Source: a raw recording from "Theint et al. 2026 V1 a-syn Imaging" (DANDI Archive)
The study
Thy1-jRGECO1a mice were injected in primary visual cortex (V1) with alpha-synuclein pre-formed fibrils, which seed aggregates like those in Lewy body dementias, or with a control solution. They were imaged awake through a cranial window over the following months, to ask how cortical alpha-synuclein pathology affects spontaneous and visually evoked activity.

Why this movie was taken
It is one of many recordings across mice, ages and conditions, not chosen for what it shows. Mouse 123, awake and head-fixed before a black screen, 8 months after injection; the file does not say fibrils or control. No stimulus is listed. Two-photon imaging of V1 upper layers, 42 µm deep. The red calcium indicator jRGECO1a brightens in neurons and their processes when they fire; it does not report aggregates. Left: fluorescence, fixed contrast. Right: same field, rise above each pixel's 30th percentile in the clip, black 0% to white +60%; faint flickering grain is photon noise. 150 frames, 0 to 59.6 s, 0.4 s apart, each averaging 4 raw frames (10 Hz), so faster events are blurred. Excerpt of a 3000-frame recording; rigidly aligned, smoothed; depth motion and bleaching uncorrected. Pixels 1.1 µm; each panel about 410 µm wide.

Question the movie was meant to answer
What spontaneous calcium activity, if any, occurs in this field without visual stimulation, where and when?

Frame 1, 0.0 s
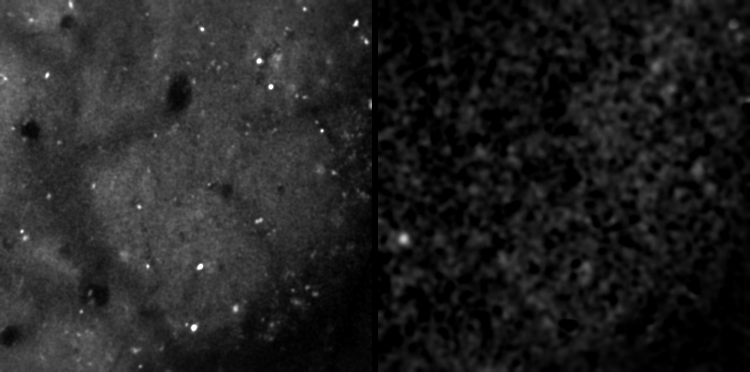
This plane, 42 µm below the surface, probably lies in layer 1 of V1, where cell bodies are sparse and pyramidal neurons from deeper layers spread their apical tufts among incoming axons. The Thy1 promoter drives jRGECO1a mainly in excitatory projection neurons, so the hazy glow across the left panel is mostly neuropil, dendrites and axons too fine to resolve. The rounded dark gaps and broad dark bands are probably blood vessels or their shadows, which contain no indicator. The compact, very bright puncta may be lysosomal indicator deposits, known for jRGECO1a [PMC4846379], or autofluorescent lipofuscin; brightness alone shows neither activity nor synuclein.

When neurons fire or dendrites spike, calcium enters and jRGECO1a brightens within tens of milliseconds. In V1 cell bodies of Thy1-jRGECO1a mice it then halves in about 0.1 to 0.2 s [PMC6181368]. Without a stimulus, any activity must come from ongoing cortical input, often tied to arousal and movement in awake mice. The recording asks how much of it survives, and in what pattern, in a cortex that may or may not carry seeded pathology.

At present the tissue is close to quiet. The neuropil shows at most a weak, diffuse elevation right of the central vessel gaps, hard to separate from noise. One compact spot near the left edge is clearly raised, by more than half. It has a punctum at its core, but a second punctum right beside it is hardly raised, so a local calcium rise is likelier than tissue movement.

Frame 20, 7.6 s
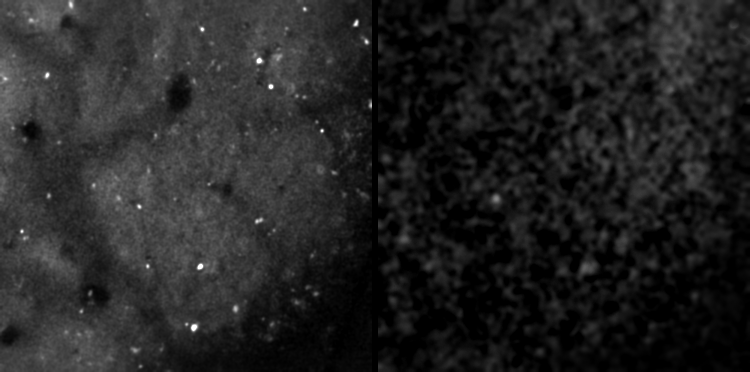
Neuropil calcium across the field rises and falls together, a modest synchronous episode made of two or more bouts rather than a few cells firing. It climbs to about 15% above baseline at 1.6 s, sinks by 2.8 s, is raised again from 3.6 to 5.6 s, then collapses to baseline by 6.4 s. By 7.6 s it is only weakly raised, mostly toward the upper right. Many axons and tuft dendrites receiving shared input, perhaps linked to arousal, would give this diffuse signal. The large vessel gap stays dark at 4.0 and 5.2 s, which favours a neuropil source over a uniform brightness change.

Small local rises appear within this: beside that vessel at 1.2 s, as a short streak at upper right at 2.4 s, and as a compact spot there at 4.0 s, fading by 5.2 s. These could be dendritic or axonal segments, or small cells, becoming active. The spot near the left edge nearly doubles in brightness at 1.6 s, dips at 2.8 s, recovers by 4.0 s and is largely lost by 6.4 s, following the neuropil while the punctum beside it hardly changes. Repeated calcium entry driven by the same input fits this better than displacement.

After the collapse, at 7.2 s, a compact source left of the central tissue flashes to about 60% above baseline with the neuropil nearly quiet, and is fading at 7.6 s. This is probably one dendrite, bouton or small cell firing on its own.

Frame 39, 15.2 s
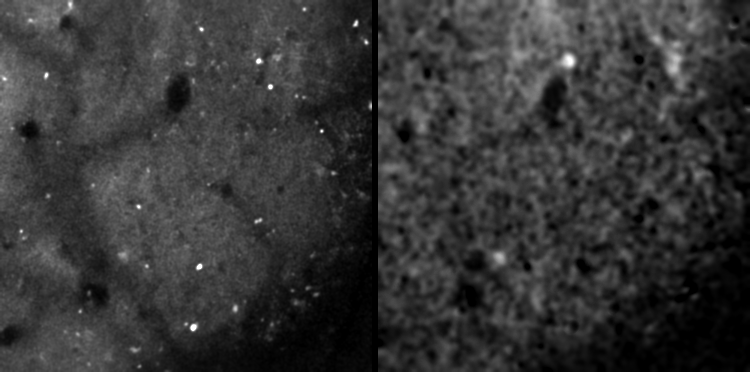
A stronger synchronous episode is building by 15.2 s, again probably from many axons and tuft dendrites receiving shared input. Neuropil calcium is close to baseline at 8.8 s, rises modestly at 9.2 to 10.0 s and settles by 12.8 s. After a brief false start at 14.0 s it falls back at 14.4 s, then climbs within 0.8 s to about 16% above baseline at 15.2 s, most strongly toward the upper edge. The vessel gaps do not share the rise, and several bright puncta show no matching rise either, as expected of inert deposits. The tissue also slips sideways by less than half a micrometre at this time. That suggests the mouse moved, which could accompany arousal-linked input, but the slip is too small to produce the wave.

Local sources stand out within this episode: a compact spot at the large vessel's edge, a patch at upper right, and a spot beside the lower-left vessel already raised at 14.0 s. The spot at the vessel's edge goes from about 20 to 70% above baseline in 0.4 s, and its glow fills a soft rounded profile around a small punctum. None of them peaks on the brightest puncta. Calcium entry into active dendrites or sparse small cells is therefore likelier than displacement, though depth motion could still contribute.

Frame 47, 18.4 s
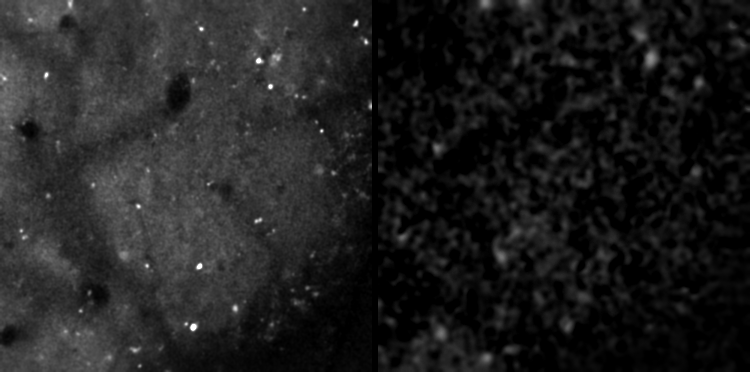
The synchronous episode comes in two waves rather than one build-up. Neuropil calcium falls from 15.2 s almost to baseline at 16.0 s, climbs again to a second and slightly larger peak at 17.2 s, and is near baseline by 18.4 s, so many axons and tuft dendrites probably received two closely spaced bouts of shared input. The second wave favours the upper right and the tissue right of the large vessel.

The spot at that vessel's edge dips and recovers with the neuropil, is still bright at 18.0 s and nearly gone at 18.4 s, as if the same input drove it. The spot beside the lower-left vessel peaks instead at 16.4 s and wanes while the neuropil is at its height, which suggests a partly independent dendrite or cell. Other sources join late: the one near the left edge is brightest at about 18.0 s, and a patch beside an upper-right punctum brightens from 17.6 to 18.4 s while the neighbouring bright puncta hold steady, favouring local calcium over a focal shift.

The dark band running from the large vessel stays low against its surroundings from 16.8 to 18.4 s, and the vessel gap itself widens by roughly 7% in area between 15.2 and 18.0 s. Activity-driven dilation of the vessel would do this, with more blood shading the tissue under the band, though motion cannot be excluded.

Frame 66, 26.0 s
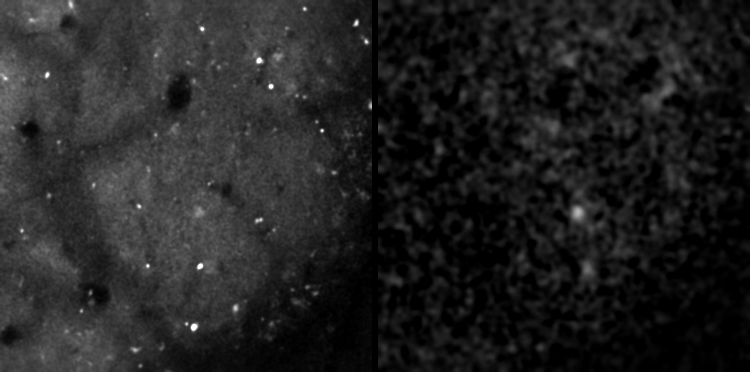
Activity shifts from strong shared waves to small local sources lighting at different times, as expected when individual dendrites or sparse cells fire without much common drive. Neuropil calcium is low at 19.6 s, rises modestly at 20.8 s, mainly toward the lower left, drops below baseline at 21.6 to 22.0 s and again at 24.4 s, then rises modestly across the field at 25.2 s.

A soft, rounded source near the lower-left vessel, probably the one that peaked at 16.4 s, is bright from 19.6 to 20.8 s and lost by 22.0 s. Another near the right edge is raised at 20.8 and 23.6 s but not at 22.4 s, so it probably fires in separate bouts. Just below the large vessel, a source flashes to about 55% above baseline at 22.0 s, when the neuropil is at its quietest, after a weaker rise at 20.8 s and before another at 24.4 s. It fills a soft ring that stays visible when dim, as a small cell body with an indicator-free nucleus would.

The strongest event is in the central tissue. A source there rises within 0.4 s to nearly 90% above baseline at 25.2 s, holds at 25.6 s and is already fading at 26.0 s. It is compact, away from the bright puncta and slow to fade, which fits a burst of firing in one small cell or dendrite. A fainter spot below it rises at about the same time beside a punctum that does not change.

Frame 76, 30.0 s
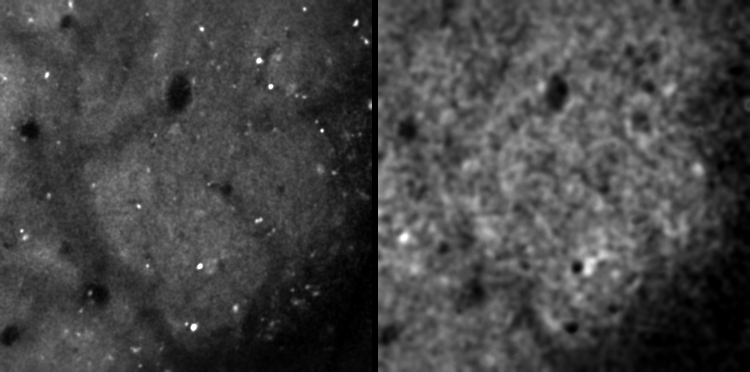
Another field-wide synchronous episode begins abruptly after a lull, so shared input has probably recruited many axons and tuft dendrites at once. Neuropil calcium is well below baseline at 28.4 and 28.8 s, then climbs in three steps from 29.2 to 30.0 s to about 25% above baseline, raised almost everywhere. The vessel gaps and several bright puncta do not rise, nor does the dim tissue at the right edge, which argues against a uniform brightness change.

The central source is almost gone by 26.8 s, so its activity was brief. The small ring-shaped source below the large vessel lights at 28.8 s, before the wave, suggesting separate drive. The soft rounded source beside the lower punctum returns at 30.0 s, as does the one near the right edge, so both probably fire with the wave.

The compact source near the left edge flashes weakly at 27.6 s, then jumps to nearly 80% above baseline at 30.0 s. The punctum beside it keeps its shape and nearly its brightness, and bright puncta in general change no more across the wave than between quiet moments. Local calcium entry is therefore likelier than a focal shift, although a small one cannot be excluded.

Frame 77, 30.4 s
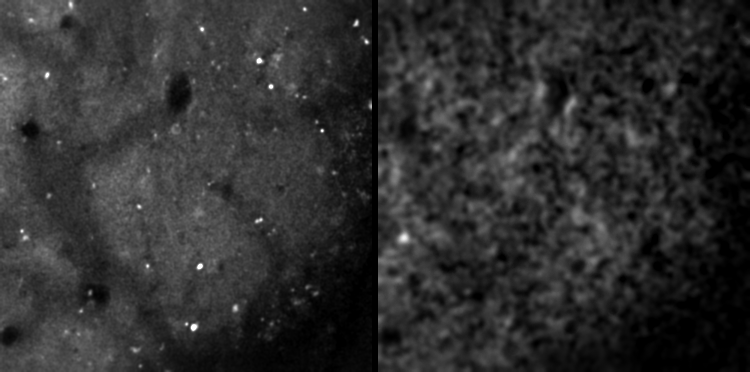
The synchronous rise is ending almost as abruptly as it began. Neuropil fluorescence falls from about 25 to 12% above baseline within 0.4 s, leaving a weak, patchy elevation, mainly left of and below the large vessel. With a half-decay of 0.1 to 0.2 s, measured in cell bodies of these mice [PMC6181368], most of the signal could clear in this time if firing simply stopped. The drop therefore needs no movement, and the remainder suggests that some axons and tuft dendrites were still firing after 30.0 s.

Local sources end at different speeds. The soft rounded source beside the lower punctum and the one near the right edge fall faster than the neuropil, as expected of cells or dendrites that stopped together. The compact source near the left edge has barely dimmed, and the ring-shaped source below the large vessel is still raised. Both flanks of that vessel hold at about 40% above baseline and now stand out against the fading neuropil. They could be active processes beside the vessel, although slight narrowing or motion of the vessel might contribute.

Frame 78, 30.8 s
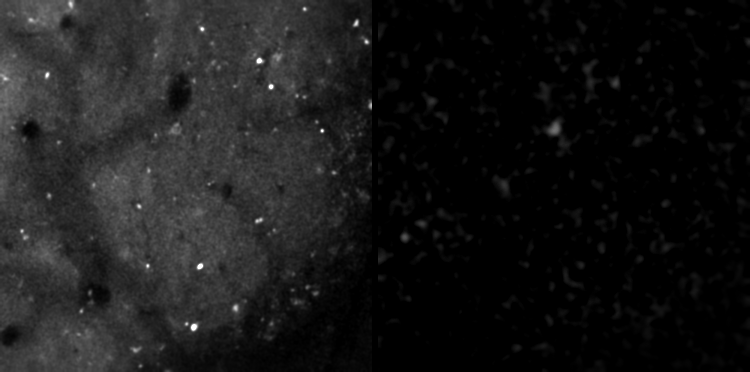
Axons and tuft dendrites have probably stopped firing together, and neuropil calcium loses its last shared elevation within 0.4 s. Less than a fifth of the remaining signal is left, which is about what clearance from jRGECO1a with a half-decay of 0.1 to 0.2 s would give once firing stops [PMC6181368]. Fluorescence now sits at or slightly below baseline almost everywhere. That baseline is drawn from the clip itself, which contains ongoing activity, so a real lull lies below it, as at 28.4 s. Several small dark gaps look slightly darker, but within the range they show at other moments, so neither a focal shift nor a change in blood is needed to explain the fall.

One source stands out just below the large vessel, where a ring seen at 30.4 s appears as a soft, filled profile. It has been raised since 28.8 s and holds at about 30% above baseline while the neuropil goes quiet. It is probably a small cell body or thick dendrite with its own prolonged activity. The vessel's bright flanks vanish with the wave, and the compact source near the left edge is fading, later than the neuropil.

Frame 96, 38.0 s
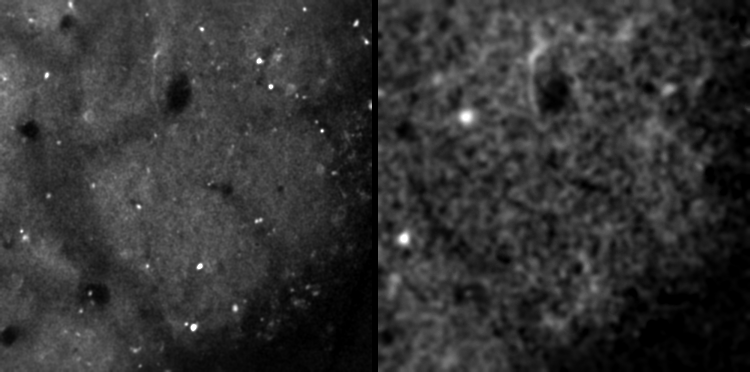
Another field-wide synchronous episode has recruited axons and tuft dendrites, after a lull with only modest shared activity. Neuropil calcium stays low until 32.4 s, rises weakly at 33.2 s, then subsides, apart from an upper-right patch at 36.8 s. It builds from 37.6 s, and by 38.0 s nearly the whole field is raised, by about 16%, while the large vessel gap stays dark.

A thin process curving along that vessel's flank now brightens and can be followed in raw fluorescence. It is probably a dendrite or axon; a fainter streak at 33.2 s may be the same one. Left of the vessel, a compact source appears from almost nothing within 0.4 s and reaches nearly 80% above baseline, filling a rounded profile. It is compatible with a small cell body or thick dendrite firing with the wave. The source below the vessel fades by 32.0 s.

The compact source near the left edge brightens again, as it did in the wave at 30.0 s, after a smaller rise at about 34.4 s. The punctum beside it does not change, so it probably shares the drive of this episode.

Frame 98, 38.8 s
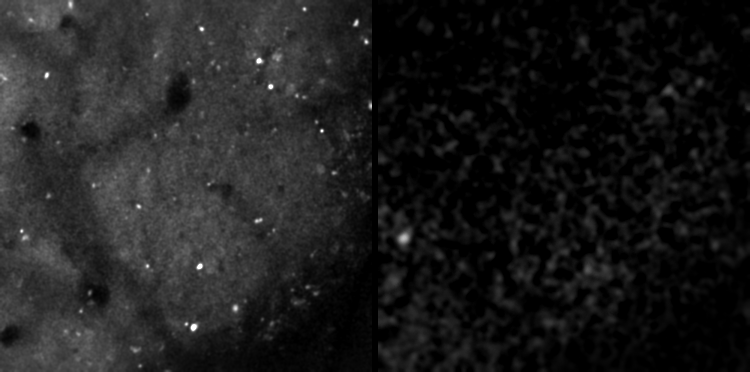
The synchronous episode ends in under a second, so axons and tuft dendrites have probably lost their shared drive. Neuropil calcium is still clearly raised at 38.4 s but falls close to baseline across most of the field by 38.8 s, with a weak remnant toward the lower tissue. This fall is no faster than jRGECO1a clears in these mice, so firing probably tapered off rather than stopping at once, and no movement is needed to explain it.

Fine structures go at different times. The process along the large vessel is mostly lost by 38.4 s, ahead of the neuropil. The rounded source left of the vessel dims from nearly 80 to 46 and then about 11% above baseline, passing through a crescent before it vanishes. A dimming cell whose brighter cytoplasm stays visible longest would look like this, although a slight shift of the plane could also trim its outline. The source beside the lower punctum reappears briefly at 38.4 s, again with a wave. The compact source near the left edge is highest at 38.0 to 38.4 s and is still clearly raised at 38.8 s, so its calcium outlasts that of the neuropil around it.

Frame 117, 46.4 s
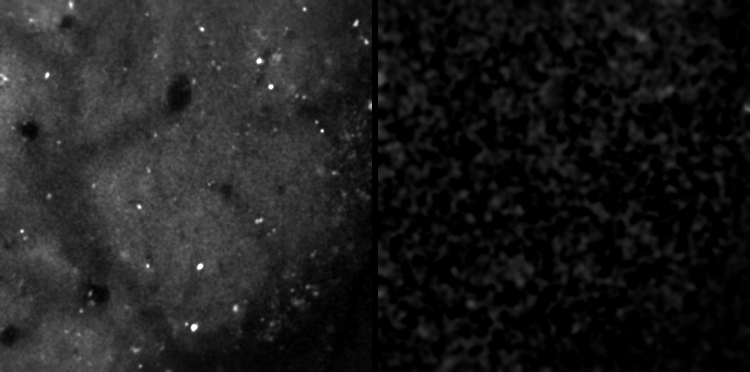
The cortex enters a quieter stretch, broken near its end by one brief shared rise. Neuropil fluorescence lies below baseline almost everywhere at 40.0 s and again at 42.4 s. Between and after these dips come weak rises, toward the left and lower left at 41.2 s and the left at 43.6 to 44.0 s, so axons and tuft dendrites are probably sharing weak, regionally uneven input. At 45.6 s the neuropil rises across nearly the whole field, to about 11% above baseline, and is back near baseline by 46.0 s. This looks like a short, smaller version of the earlier waves.

A compact source left of the central tissue flashes with it, to about 80% above baseline at 45.6 s, and is mostly gone 0.4 s later. It lies where a source flashed alone at 7.2 s, so it is probably the same dendrite, bouton or small cell, which joins the shared drive only sometimes.

The source below the large vessel is raised at 40.0 to 40.8 s, lost by 41.2 s and raised again at 42.8 s, all while the neuropil is low. Such repeated activity out of step with the field fits a cell or dendrite with its own drive. The compact source near the left edge is back to baseline by 40.0 s.

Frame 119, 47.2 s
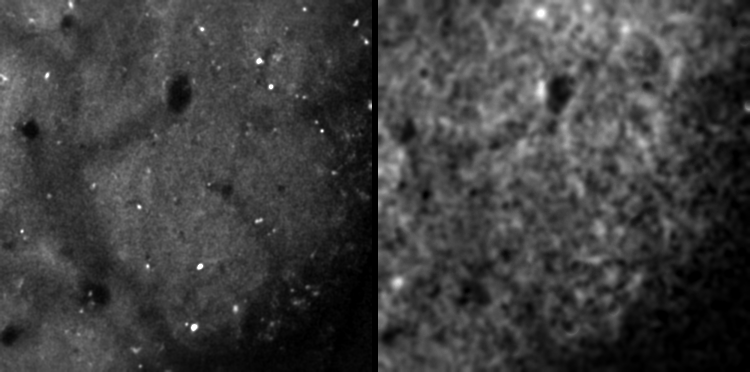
Shared input has probably recruited axons and tuft dendrites across the field again. Neuropil calcium goes from near baseline at 46.4 s to a nearly uniform rise at 46.8 s, and is higher still at 47.2 s, about 22% above baseline and strongest in the upper tissue. This build-up over two steps fits calcium accumulating over a short bout of firing. The large vessel gap and the dim right margin rise little or not at all, and most bright puncta show no matching increase.

Local sources join at different times. A compact spot near the lower-left edge is raised at 46.8 s and brighter at 47.2 s, while a spot at the upper edge and a short segment on the large vessel's left flank stand out most at 47.2 s. That flank also lit at 30.0 s, so a dendrite or axon sharing this drive is plausible. A source at the left border of the field brightens slightly ahead, from 46.4 s. The small dark gaps look crisper because the tissue around them has brightened; they are no darker against their surroundings than usual, so they give no sign of motion.

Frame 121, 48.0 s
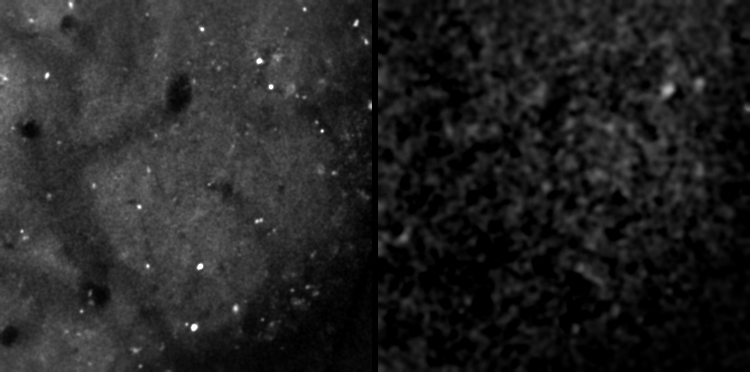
The shared drive is ending, and neuropil calcium declines over about 0.8 s. It falls from 22 to about 14% above baseline by 47.6 s, lingering longest in the upper right and right of the large vessel, and is only weakly raised by 48.0 s. jRGECO1a clears faster than this in these mice [PMC6181368], so axons and tuft dendrites probably kept firing at a falling rate, longest toward the upper right. The spots at the upper edge and on the large vessel's left flank fade by 47.6 s, ahead of the remaining neuropil signal.

One compact source in the upper right instead brightens to nearly 70% above baseline at 47.6 s and outlasts the wave, with a smaller neighbour clear by 48.0 s. The first coincides with a soft, rounded profile beside bright puncta that do not change, and it lit in the same place at 4.0 s. It is therefore probably a small cell body or thick dendrite firing late. The compact source near the left edge rises late as well, more weakly.

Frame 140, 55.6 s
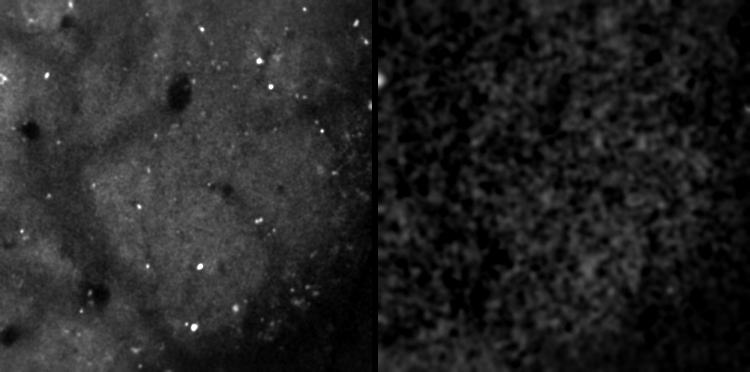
Shared drive returns twice in this interval, so axons and tuft dendrites probably receive two more bouts of common input. Neuropil calcium is back near baseline at 48.8 s, rises again at 49.2 s, most strongly toward the upper edge, and peaks at 50.0 s, about 18% above baseline. It drops almost to baseline by 50.4 s and well below it at 50.8 s. After a small rise at 51.6 s and a quiet spell, it climbs from 54.4 s to a second strong peak at 55.2 s, again about 18% and nearly field-wide, and has largely faded by 55.6 s. The large vessel stays dark throughout.

The brightest local event comes with the first bout. A source near the upper edge more than doubles in brightness at 49.6 s and is lost by 50.8 s, leaving faint the curved profile it filled, so it is probably a small cell or thick dendrite. The upper-right source of 48.0 s sinks by 49.2 s and returns at 50.0 s. The large vessel's left flank lights at 50.0 s and more weakly at 55.2 s, and the spot near the lower-left edge rises in both bouts, so these probably share the drive.

Faint sources toward the central right at 53.2 s barely exceed noise. At 55.6 s a source at the left border of the field is bright. It is not the compact one near the left edge that lit in earlier waves, which stays nearly quiet here.

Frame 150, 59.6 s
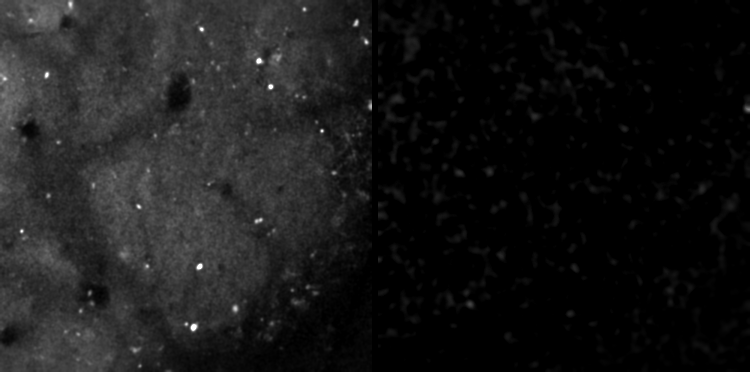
A final brief synchronous episode recruits axons and tuft dendrites, then the cortex returns to near quiet. The remaining rise of 55.6 s is gone by 56.0 s, and neuropil fluorescence lies below baseline almost everywhere until 56.8 s. It jumps to about 15% above baseline at 57.2 s, holds at 57.6 s with the large vessel dark, and is back near baseline by 58.0 s. Both the fall after 55.6 s and this one are about as fast as jRGECO1a clears, so firing probably stopped nearly at once across the field. Only a faint, patchy elevation follows.

A very faint spot on the large vessel's left flank appears at 56.8 s, before the wave, but is close to noise. At 57.6 s a soft source with a short tail stands out along the left border of the central tissue, away from bright puncta, and is gone by 58.0 s. It is probably a dendrite or small cell firing with the wave.

The source at the left border of the field fades by 56.4 s and brightens again at 57.6 s, with the wave. Fine processes near the right edge are sharper by 59.6 s without a matching calcium rise. They have sharpened gradually over the whole minute, so slow drift in focus is likelier there than firing.

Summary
In this plane, probably layer 1 of V1, apical tuft dendrites and axons form a dense neuropil whose pooled calcium reports shared input, while sparse compact sources report individual dendrites or small cells. Without a stimulus, the neuropil alternated between near quiet and brief field-wide rises of about 15 to 25%. Modest shared activity came between 1.2 and 5.6 s, then a two-peaked episode at 15.2 and 17.2 s. Between 18.4 and 28.8 s, local sources dominated, with only modest shared rises. Strong waves followed at 30.0, 38.0, 47.2, 50.0, 55.2 and 57.2 s, with a smaller one at 45.6 s, before the cortex quietened by 59.6 s. Most built and faded within about a second, no faster than jRGECO1a clears in these mice [PMC6181368]. Large vessel gaps stayed dark and bright puncta rose no more than the tissue around them, which supports a neuropil source over a change in brightness of the whole image. Puncta changed no more across waves than between quiet moments, so large focal shifts are unlikely. Focus drifted slowly at the right margin, and small depth motion cannot be excluded.

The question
The movie largely answers it. Spontaneous activity very probably occurs, chiefly as synchronous neuropil rises across nearly the whole field, weakest at the dim right margin. The 47.2 s frame shows this well, with neuropil raised and the large vessel dark, against near quiet at 28.8 and 59.6 s. Local activity is also present, often independent of the waves. The clearest cases are the source below the large vessel at 22.0 s, with the neuropil at its quietest, and the central source that reaches nearly 90% above baseline at 25.2 s and fades over about 1.5 s. Others flash with a wave, as at 38.0, 45.6 and 49.6 s. The nature of these sources remains uncertain, and the movie cannot show any effect of synuclein.

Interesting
The waves do not keep a steady rhythm. Some come alone after gaps of about 8 to 13 s, others in pairs 2 to 3 s apart, as at 15.2 and 17.2 s, 47.2 and 50.0 s, and 55.2 and 57.2 s. In V1, the tuft branches of single layer 5 neurons fire almost together in darkness, and locomotion raises their calcium [PMC6974354], so fluctuating arousal or movement could drive these bouts. Confidence in the link is low. Pupil and locomotion recordings over all 3000 frames would test it.

Several compact sources fill soft rings or crescents that look like small cell bodies with an unlabelled nucleus, which would be unexpected for excitatory neurons this shallow. They could instead be thick dendrites cut across. I am fairly confident that they carry calcium transients, but not of their identity. A structural stack through the plane would show whether they continue downward as dendrites.

Two of the larger vessel gaps, the large one and the lower-left one, tend to be slightly wider about 0.4 to 1.2 s after the neuropil rises, by a few percent in area, while two other gaps show no such lag. This could be blood flow responding to activity, or an effect of the changing brightness around each gap. Confidence is low to moderate. Labelling plasma and measuring diameter would separate them.

